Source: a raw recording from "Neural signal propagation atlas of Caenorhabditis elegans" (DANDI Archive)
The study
The authors stimulate head neurons one at a time with light in immobilized but awake C. elegans while imaging calcium across the head, to measure how activity propagates between neurons and compare this with the anatomical wiring.

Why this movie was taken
It is an excerpt from one of many recordings collected for the atlas, not chosen for what it shows, so it may be uneventful. The animal is a young adult, wild-type background (strain AML462), with nuclear GCaMP6s (brighter when calcium is higher) and the light-activated actuator GUR-3/PRDX-2 throughout its neurons. Left: fluorescence; small spots are neuronal nuclei, much larger blobs probably not neurons. Right: dF/F against the first 7 s, orange up, blue down, saturating at ±100%, each frame averaged with the one before. Two-photon pulses are aimed at URADR (7.4-7.9 s; 72% from left, 64% from top of each panel) and ASER (39.9-40.4 s; 53%, 49%). A ring marks the aim from 3 s before each pulse, red during it. Each frame is a maximum projection of about 25 planes, 2 volumes/s, 0 to 58.99 s. Depth is lost and overlapping nuclei merge. Motion and bleaching are uncorrected; movement gives paired orange and blue edges, and a flash only during a pulse can be laser artefact. Scale not recorded; the view may be rotated or mirrored.

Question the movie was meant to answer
Does calcium change in the targeted neuron or in other neurons around each pulse, and if so where, when and in which direction?

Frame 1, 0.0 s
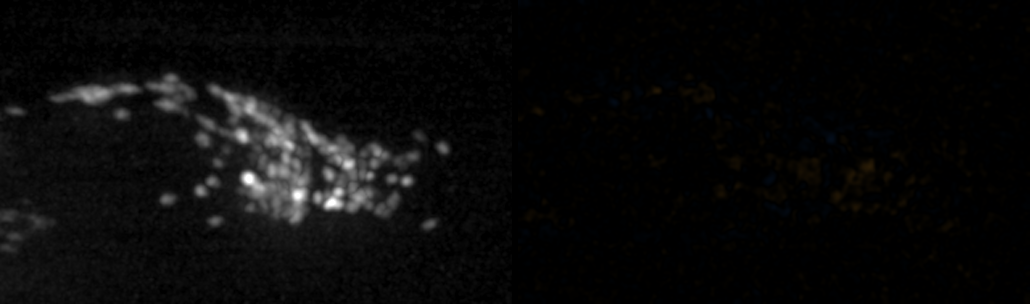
The head nervous system of an immobilized but awake young adult worm is at rest before any stimulus. Its neurons signal through chemical synapses, gap junctions and diffusing neuropeptides, mostly with graded potentials that open calcium channels. Nuclear GCaMP6s reports the calcium that follows, somewhat slowly, and nuclear brightness also depends on expression, so a bright nucleus is not necessarily an active neuron.

The nuclei form two dense groups with a narrow, nucleus-poor gap between them, probably where the nerve ring, the main synaptic neuropil, passes. The URADR target lies in one group and ASER in the other; since URA cell bodies sit ahead of the ring and ASER behind it, the nose probably points away from the ASER group. The trailing strand of nuclei may belong to the ventral cord.

GUR-3/PRDX-2 lets a focused light pulse depolarize one chosen neuron, testing who follows. URADR is a head sensory-motor neuron; ASER is a salt-sensing amphid neuron known from other work to respond to falling salt.

At present, calcium sits close to baseline: dF/F is only faintly raised in patches of both groups, with weak decreases between them. That fits small spontaneous fluctuations, slight bleaching across the baseline window, or noise, and shows no coordinated activity.

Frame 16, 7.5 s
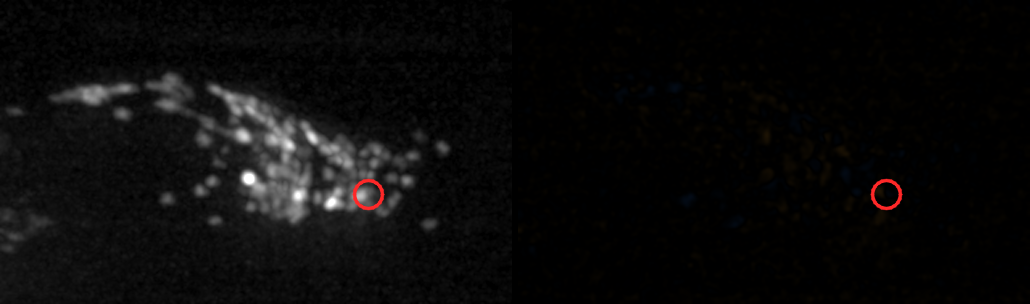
The head neurons stay near resting calcium through the pre-stimulus period, and URADR is now being driven without yet showing a clear response. The pulse began only about 0.1 s ago. GUR-3, working with PRDX-2, must first turn light into a depolarizing current, probably through light-generated peroxide; both are needed for peroxide sensing in the I2 pharyngeal neurons (PMC9521893). Calcium must then enter, reach the nucleus and bind GCaMP6s. With two volumes per second and each dF/F frame averaged with the one before, silence here does not mean the stimulus failed.

A glow does appear on the tail side of the aim, clear of the flicker in raw GCaMP6s though faint in dF/F. It arrives too early for nuclear calcium and spreads beyond one nucleus, so it is probably light from the laser itself.

Scattered nuclei behind the probable nerve ring are also slightly raised, but similar weak ups and downs came and went before the pulse, so they are not evidence of signal spreading from URADR. The patches at 0 s had faded by 1 s, too quickly for slow bleaching, which favours noise, slight movement or brief spontaneous fluctuations.

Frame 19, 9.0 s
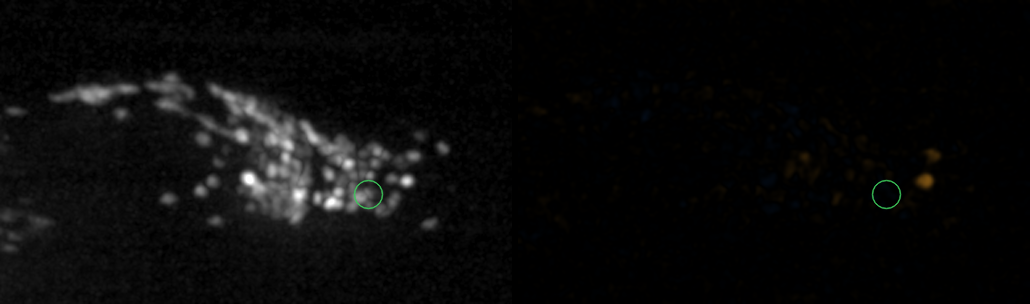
Two neurons at the nose end of the anterior group are now raising their calcium together, while URADR itself still shows no clear rise. In raw GCaMP6s both are clearly up by 8.5 s, about 0.6 s after the pulse ended, with a hint in the farther one already at 8.0 s. By 9.0 s the neuron nearer the target has nearly doubled its brightness and the other is up by about 60%. Growth after the light is off, confined to whole nuclei with no matching decrease beside them, favours calcium entry over laser artefact or movement; the glow at the aim itself was gone by 8.0 s.

Their near-simultaneous onset suggests common drive, perhaps through synapses or gap junctions from URADR, or coupling to each other. A silent target weakens that reading but does not rule it out: URADR's nuclear signal could be small or hidden by overlapping cells. Spontaneous activity or off-target light activation are alternatives, and one pulse cannot separate them. The weak rises behind the probable nerve ring remain within flicker, so no wider spread is evident.

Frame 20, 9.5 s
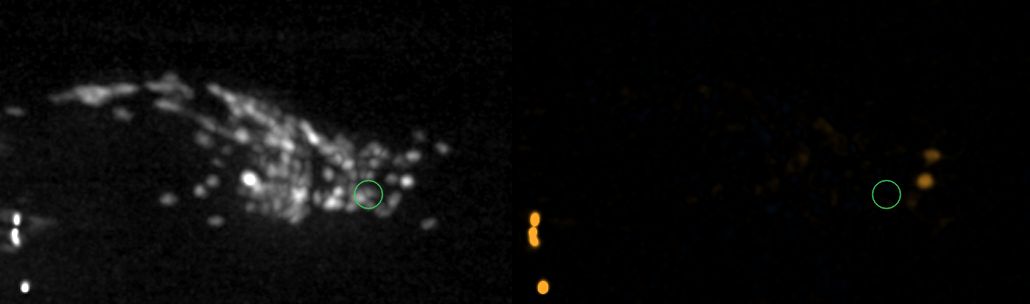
The two neurons at the nose end hold their raised calcium about 1.6 s after the pulse ended, and the one farther from the target catches up. Its raw GCaMP6s climbs from about 60% to 95% above rest within half a second, while the nearer one stays level at a similar height. Their persistence makes a noise flicker less likely and fits sustained depolarization, slow calcium clearance from the nucleus, or both. Similar sizes with slightly different time courses fit a shared input better than simple copying of one by the other, though noise could account for a one-volume difference. URADR itself still shows no clear rise, so drive from URADR remains unproven.

A few nuclei along the edge of the nerve-ring gap also look faintly brighter, in raw GCaMP6s as well as dF/F. This could be the start of wider recruitment, but it is still close to flicker.

The intense spots far behind the head ganglia are probably not neuronal calcium: they reach saturation within one volume, outshine every nucleus and do not match the faint shapes seen there before. Because the light is already off, a direct pulse artefact is unlikely too; a detection glitch or bright non-neuronal material is more plausible.

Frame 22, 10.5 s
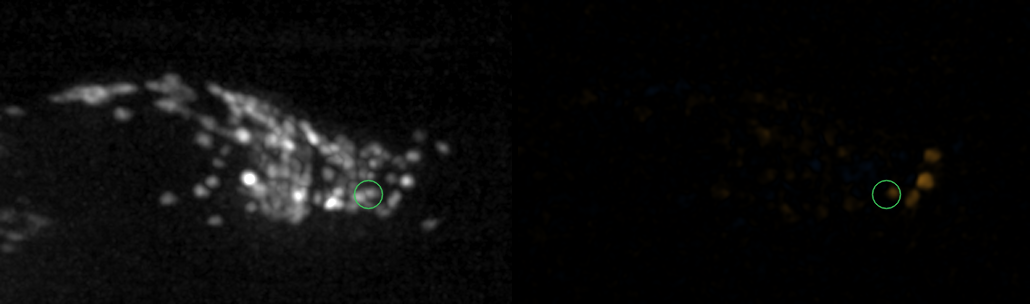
A third neuron at the nose end, between URADR and the first pair, is now raising its calcium. A faint trace at 9.5 s strengthens through 10.0 and 10.5 s across its elongated nucleus, or possibly two overlapping nuclei. The first pair stays elevated, so the response is growing to include a near neighbour. A later onset could mean weaker or indirect drive, or simply slower calcium build-up.

A rise also begins inside the URADR target, on its nose side. Raw GCaMP6s there is about 50% above rest at 10.0 s, roughly 2 s after the pulse ended, and nearly 90% at 10.5 s. It could be a late URADR signal or an adjacent cell. The surrounding nuclei keep their positions, so movement in the plane of view does not explain it.

The faint brightening along the nerve-ring gap did not build, which weakens the case for recruitment there. The intense distant spots lasted only one raw volume (averaging carried them to 10.0 s in dF/F), supporting a detection glitch.

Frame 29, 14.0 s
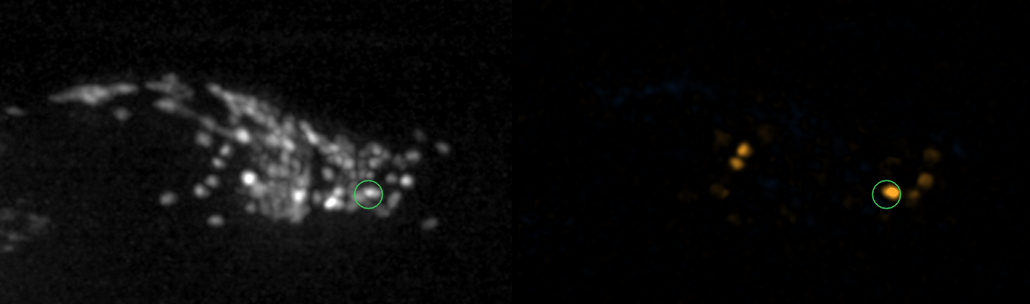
The neuron at the URADR target now shows a strong, sustained calcium rise. Its signal grew steadily, reached display saturation around 12.5-13.0 s and peaked at roughly 3 to 4 times its resting brightness in raw GCaMP6s. Such growth confined to one nucleus is calcium, not movement. This is probably URADR, perhaps depolarized by lingering peroxide or network feedback, but the signal sits toward the nose side of the aim, so an adjacent cell remains possible.

Two adjoining neurons at the rear of the group behind the probable nerve ring also switch on. One is faintly up from about 11 s, both are clear by 13.0 s, and they are still climbing at 14.0 s; a few nuclei nearby rise weakly. Their joint rise suggests shared input or coupling, either downstream of URADR or in a spontaneous network event.

The first nose-end pair is easing down as the target peaks, while the third nose-end neuron holds. Because all three began no later than the target, simple relay from it does not readily explain the pair, unless its nuclear signal lagged its output.

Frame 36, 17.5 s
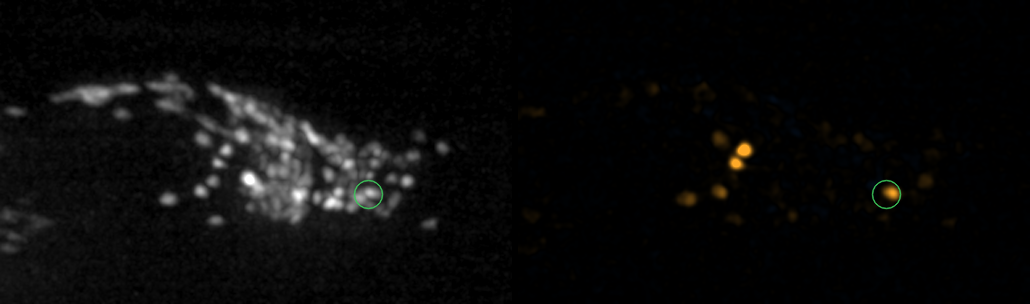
The pair of neurons behind the probable nerve ring is now the most active part of the head, while the target response passes its peak and the nose-end response winds down. Calcium in both rear neurons climbs from 14.0 s to display saturation by about 15.5 s in one and 17 s in the other, and raw GCaMP6s shows both still rising after that. A ramp this long after the brief pulse suggests sustained depolarization, probably through recurrent input, coupling or slow peptide signalling; a spontaneous change in network state remains possible. An adjacent nucleus farther back strengthens weakly, most clearly from 16 s, perhaps through the same input.

The neuron at the URADR target eases only about a fifth below its peak and then holds, whereas the nose-end neurons lose roughly half of their rise, as expected if calcium entry there has fallen and clearance takes over. The pair and the target are therefore active together, with the pair lagging, so delayed transmission from the target remains possible.

Two other rear nuclei are raised by a third to a half but seem to dim at 16.5 s and recover by 17.5 s. They flickered together before the pulse as well, so this wavering is probably uneven depth sampling rather than calcium. Faint increases elsewhere at 17.5 s, even far from the ganglia, look like flicker rather than new recruitment.

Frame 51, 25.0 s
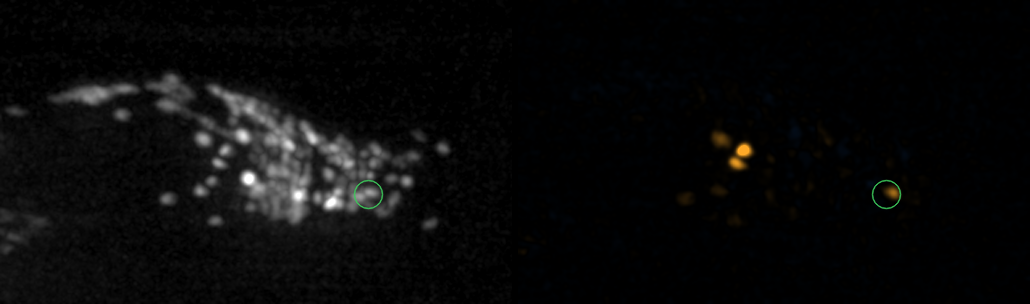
The head is settling into a split state: the anterior response keeps decaying, while the pair behind the probable nerve ring stays active long after the pulse. One of the pair remains at display saturation through 25.0 s, and its partner holds until about 24 s, then dims. In raw GCaMP6s the saturated member peaks near 20-21 s and has lost about a quarter of its rise by 25.0 s, so even it is past its maximum. The climb lasted some 9 s, which needs continued calcium entry over that time, from sustained depolarization or recurrent input; the later decline could be slow clearance. A spontaneous origin remains possible. The adjacent nucleus farther back strengthens modestly and stays raised, which is compatible with shared drive.

The neuron at the URADR target holds until about 19 s, then declines to about half of its peak, still roughly twice its resting brightness at 25.0 s. The nose-end neurons return to near baseline by 22.5 s. Several weaker rear nuclei remain raised by a quarter to a half, so the rear activity is broader than the pair alone, although their quick wavering is probably uneven sampling. No new neuron is strongly recruited.

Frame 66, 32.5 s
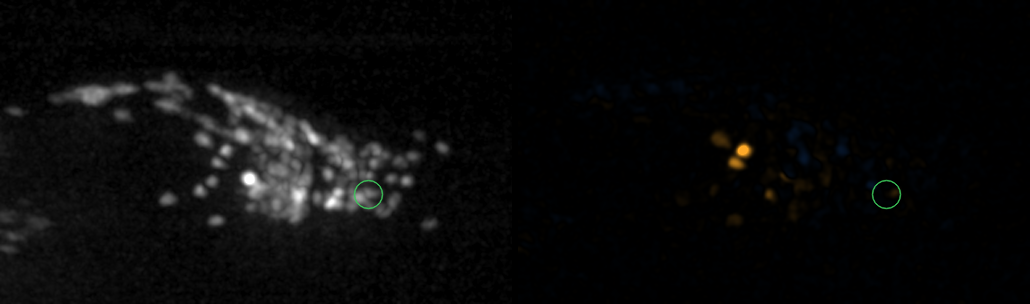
The URADR-target neuron continues its recovery while the pair behind the probable nerve ring stays active, now past its peak. Target calcium is still about twice rest at 26.0 s, falls to roughly half above rest by 28 s, and then lingers at 30-50% in raw GCaMP6s to 32.5 s, almost invisible in dF/F. Its transient has therefore lasted more than 20 s, and the pair stays high while the target fades. Both members decline slowly in raw fluorescence, which display saturation partly hides for the brighter one; its brief dip around 29-31 s coincides with flicker shared by other nuclei, so it is no firm sign of renewed entry. Continued calcium entry and slow clearance both remain possible. The adjacent nucleus farther back fluctuates but stays raised.

One small nucleus between the pair and the nerve-ring gap rises from 26.5-27 s to about 80% above rest and persists. Coming some 19 s after the pulse, this is probably spontaneous or slow network activity.

Decreases grow around the gap. One nucleus beside the ASER aim loses about a quarter to a third of its brightness, while the median nucleus across the head is unchanged and positions hold. That selectivity argues against uniform bleaching; a small shift in depth or a real fall in calcium could explain it. It leaves an uneven baseline for the ASER pulse.

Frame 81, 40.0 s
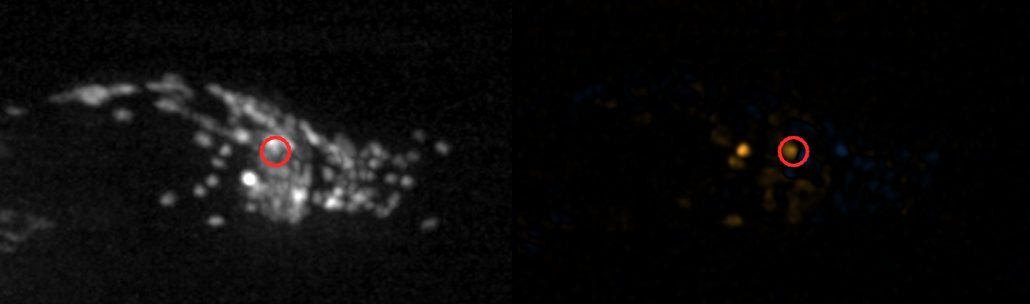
The ASER pulse produces an immediate glow over its aim, while ASER's own calcium response is not yet established. The glow appears at 40.0 s, after only a faint trace at 39.0 s, and spreads across the aim and over adjoining nuclei instead of filling a single nucleus. A similar one-volume glow marked the URADR pulse well before that target rose, and other recordings of this kind show one at each targeted neuron checked. Laser light is therefore the likeliest source; calcium entering after GUR-3/PRDX-2 depolarizes the cell should outlast it. The decrease on the aim's nose side preceded the pulse, so it is not ASER-driven inhibition.

The active pair behind the probable nerve ring was already winding down, each member having lost at least a third of its rise since 32.5 s, and the adjacent nucleus farther back fades too. Their decline began before the pulse, so ASER did not trigger it; a weakening common drive or slow clearance would fit. The small nucleus between pair and gap also fades.

The URADR-target neuron reaches its starting level by about 34 s and then slips some 20% below it by 39 s. That could be calcium below its earlier level or a slight change in depth.

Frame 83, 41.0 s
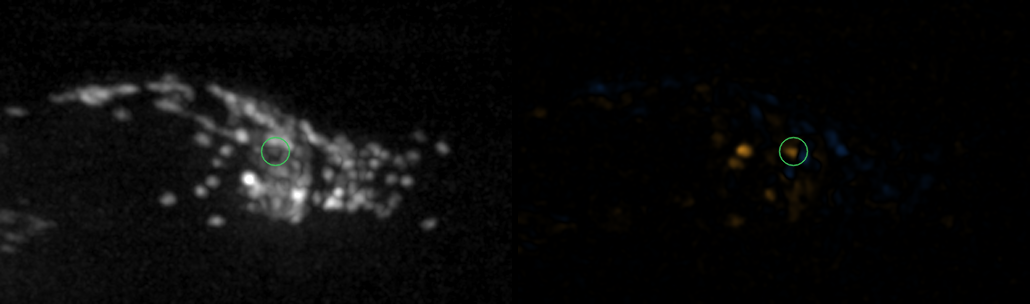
ASER shows no clear calcium response yet: the glow over its aim lasts just past the pulse, then drops away. Raw GCaMP6s at the aim is still bright at 40.5 s but back near its pre-pulse level by 41.0 s. The dF/F rise therefore peaks at 40.5 s and shrinks at 41.0 s, when the remainder is largely carried over by averaging.

GCaMP6s usually takes seconds to lose a strong calcium signal, so a fall this fast, from a glow that spread beyond the nucleus, points to laser artefact. A small real rise could lie beneath it, and URADR's slow onset means a late response is still possible.

No other neuron is clearly recruited. The neighbours of ASER stay at their earlier level through the pulse. The active pair behind the probable nerve ring stays raised, its brighter member lower than at 40.0 s, continuing the earlier decline. Decreases along the nerve-ring gap show no step at the pulse, so there is no sign of rapid inhibition from ASER.

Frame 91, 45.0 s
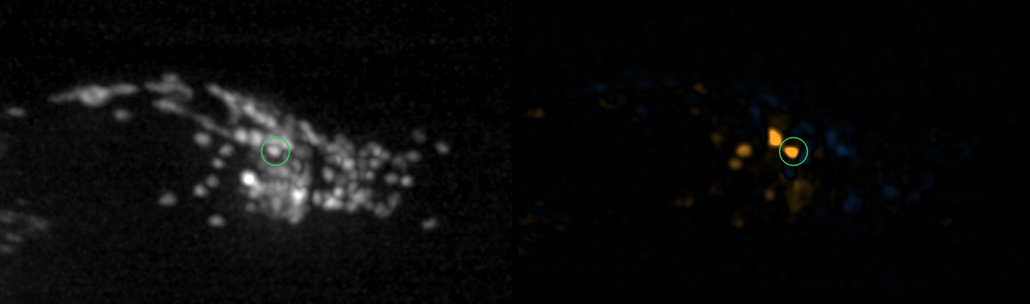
ASER now mounts a strong, delayed calcium response, together with a neighbouring neuron just behind it, farther from the nose. The pulse-time glow is gone by 41.0-41.5 s. The target then climbs from about 42.0 s, roughly 1.6 s after the light ended, reaches display saturation by about 44 s, and by 45.0 s is about four times its resting brightness in raw GCaMP6s. Unlike the glow, this rise is confined to a compact nucleus. URADR's similar lag makes slow GUR-3/PRDX-2 depolarization, probably through lingering peroxide, more plausible for both targets.

The neighbour rises from 42.0 s too, in step with ASER and to a similar height, although it showed no flash at the pulse. That favours coupling, common input or off-target actuator activation over slow relay from ASER, though fast transmission cannot be resolved at this rate.

The older rear pair stays raised but lower than before the pulse, so it is not re-engaged. Decreases around the gap deepen: one nucleus on its nose side goes from about 20% to nearly 40% below its starting level. That decline began before the pulse, so ASER-driven inhibition is not shown.

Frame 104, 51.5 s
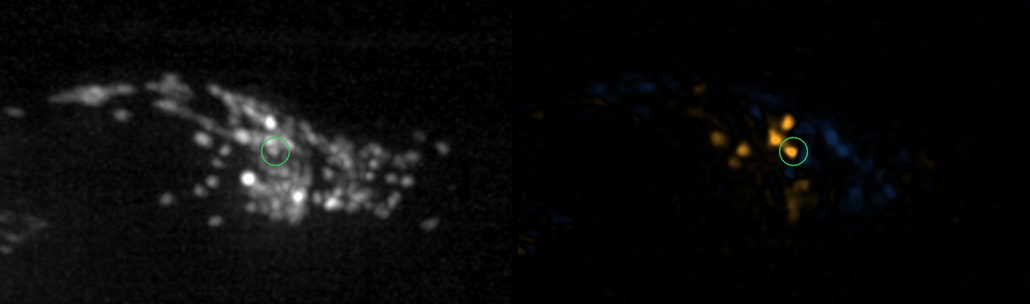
The ASER response now includes a third neuron, while the first two pass their peak. This neuron lies close by, on the side of the strand of nuclei. It is about 20-25% above rest from 45 s, forms a distinct bright nucleus by 47.0 s, and reaches about 2.5 times its resting brightness in raw GCaMP6s by 51.5 s. No matching decrease sits beside it, so this is calcium rather than movement. Starting roughly 3 s after ASER's rise and building more slowly, it could reflect slow or multistep signalling from the active neurons, perhaps peptides or gradual depolarization, but a spontaneous event remains possible.

ASER stays saturated in dF/F, yet its raw rise has fallen by about a quarter since 45-48 s, so saturation hides a decline. Its neighbour also weakens.

Farther back, the nucleus beyond the older rear pair, which faded before the pulse, strengthens again, unevenly. Two hazier nuclei on the side of ASER away from the strand are also up by about a half. The pair's brighter member levels off.

Several anterior and gap nuclei now sit 20-45% below their starting level. Some declined from before the pulse, but at least one drops by about 30% at 45-46 s. The median nucleus has barely changed, so uniform bleaching does not explain this; inhibition and a small tilt or depth shift remain open.

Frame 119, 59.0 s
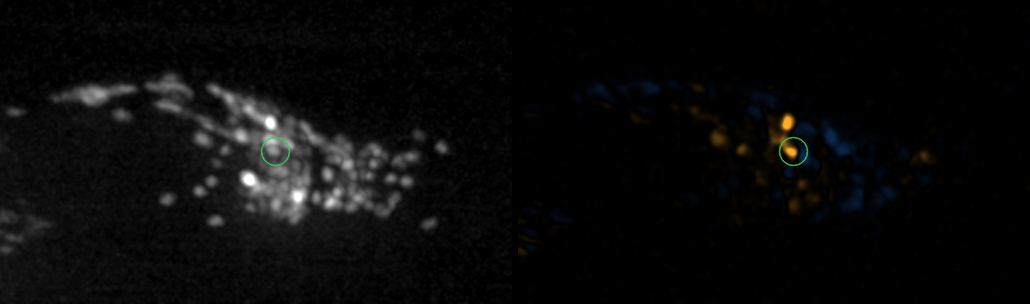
The ASER response is separating: its early partner recovers while the late recruit stays on. The neighbour just behind ASER, which rose in step with it, loses calcium steadily from 51.5 s and by 59.0 s keeps about a quarter of its peak rise, still some 80% above rest. ASER still saturates dF/F in a compact core at roughly three times resting brightness, and the third neuron, beside the strand of nuclei, holds a steady plateau with bright raw GCaMP6s. Their different durations suggest the cells differ in calcium entry or clearance, and argue against a single coupled unit; the third neuron probably has its own sustained depolarization or ongoing input.

The older rear pair keeps fading. Its brighter member drops around 53 s and its faint partner is almost gone by 55.0 s, while the nucleus beyond them wavers but stays raised. Diffuse rises on the side away from the strand shrink a little. One of the early nose-end neurons, the one that lay farther from URADR, is up again by 10-20%, too little to call recruitment.

Decreases persist in a minority of nuclei: some along the gap and the URADR target sit nearly half below their starting level, while the median nucleus is almost unchanged. Their onsets differ, some before the ASER pulse and some after, so inhibition remains unproven but is not excluded by bleaching. Both targets show delayed rises, but one pulse each cannot prove that either drove the other cells.

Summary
Head neurons of this immobilized worm signal through synapses, gap junctions and peptides; nuclear GCaMP6s reports the resulting calcium with a lag. Before stimulation calcium stayed near rest. After the URADR pulse (7.4-7.9 s), two nose-end neurons rose by 8.5 s and a third by 10.5 s. The nucleus at the URADR aim, probably URADR, rose from 10.0 s, saturated the display by 13 s, was still about half-maximal at 25 s and reached its starting level by about 34 s. Behind the probable nerve ring, a pair of neurons rose from 11-13 s, saturated by about 17 s and peaked near 20 s in raw fluorescence. It outlasted the target's transient but was already declining before the second pulse.

At each pulse a brief glow, probably laser light, covered the aim; at ASER (39.9-40.4 s) it was gone by 41.0-41.5 s. ASER and a neighbour then climbed together from about 42.0 s, and a third neuron joined from about 45 s, distinct by 47 s. By 59 s the neighbour had lost about three quarters of its rise, while ASER and the third neuron stayed high.

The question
The movie answers this partly. Calcium rose at both targets, about 2 s after each pulse ended: from 10.0 s at the URADR aim (strong at 13-14 s) and from 42.0 s at ASER (saturated by about 44 s). The signal at 40.0-41.0 s is mostly transient flash. Other neurons also rose: the nose-end pair (from 8.5 s), a third nose-end neuron (9.5-10.5 s) and the rear pair (11-20 s) after URADR; the neighbour (from 42.0 s) and third neuron (from 45 s) after ASER. Clear cell-by-cell changes with a pulse-related timing were increases. A minority of nuclei around the gap, in the anterior group and at the URADR target ended 20-48% below their starting level. The median nucleus barely changed and positions held, so this is not uniform bleaching or movement in the plane of view, but onsets ranged from before to after the ASER pulse, and a shift in depth cannot be separated from a real fall in calcium. With one pulse per target, overlapping nuclei and early nose-end rises, the movie cannot establish that either target drove the others.

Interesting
1. Both targets rose about 2 s after their pulses ended. Lingering peroxide acting through GUR-3/PRDX-2, or network feedback, could explain this. The delay is clear at ASER and likely at URADR, whose identity is less certain; the cause is a guess. Repeat pulses in animals lacking the actuator and in synaptic release mutants, with faster imaging.

2. The rear pair kept climbing for about 9 s and then faded to half over some 17 s, outlasting the URADR-aim neuron. Display saturation makes this look flatter than it was. It could be a persistent network state, intrinsic plateau depolarization or, late on, slow clearance. The persistence is clear; its mechanism and any link to URADR are uncertain. Compare repeated and sham pulses, then silence one member while both are active.

3. ASER's neighbour rose with it but recovered sooner, whereas the third neuron joined about 3 s later and stayed on. Fast shared input or off-target activation could drive the first, and slow peptide signalling the second. The timing is fairly certain, the mechanisms speculative. Identify the cells by NeuroPAL, shift the aim slightly, and test innexin and unc-31 mutants.

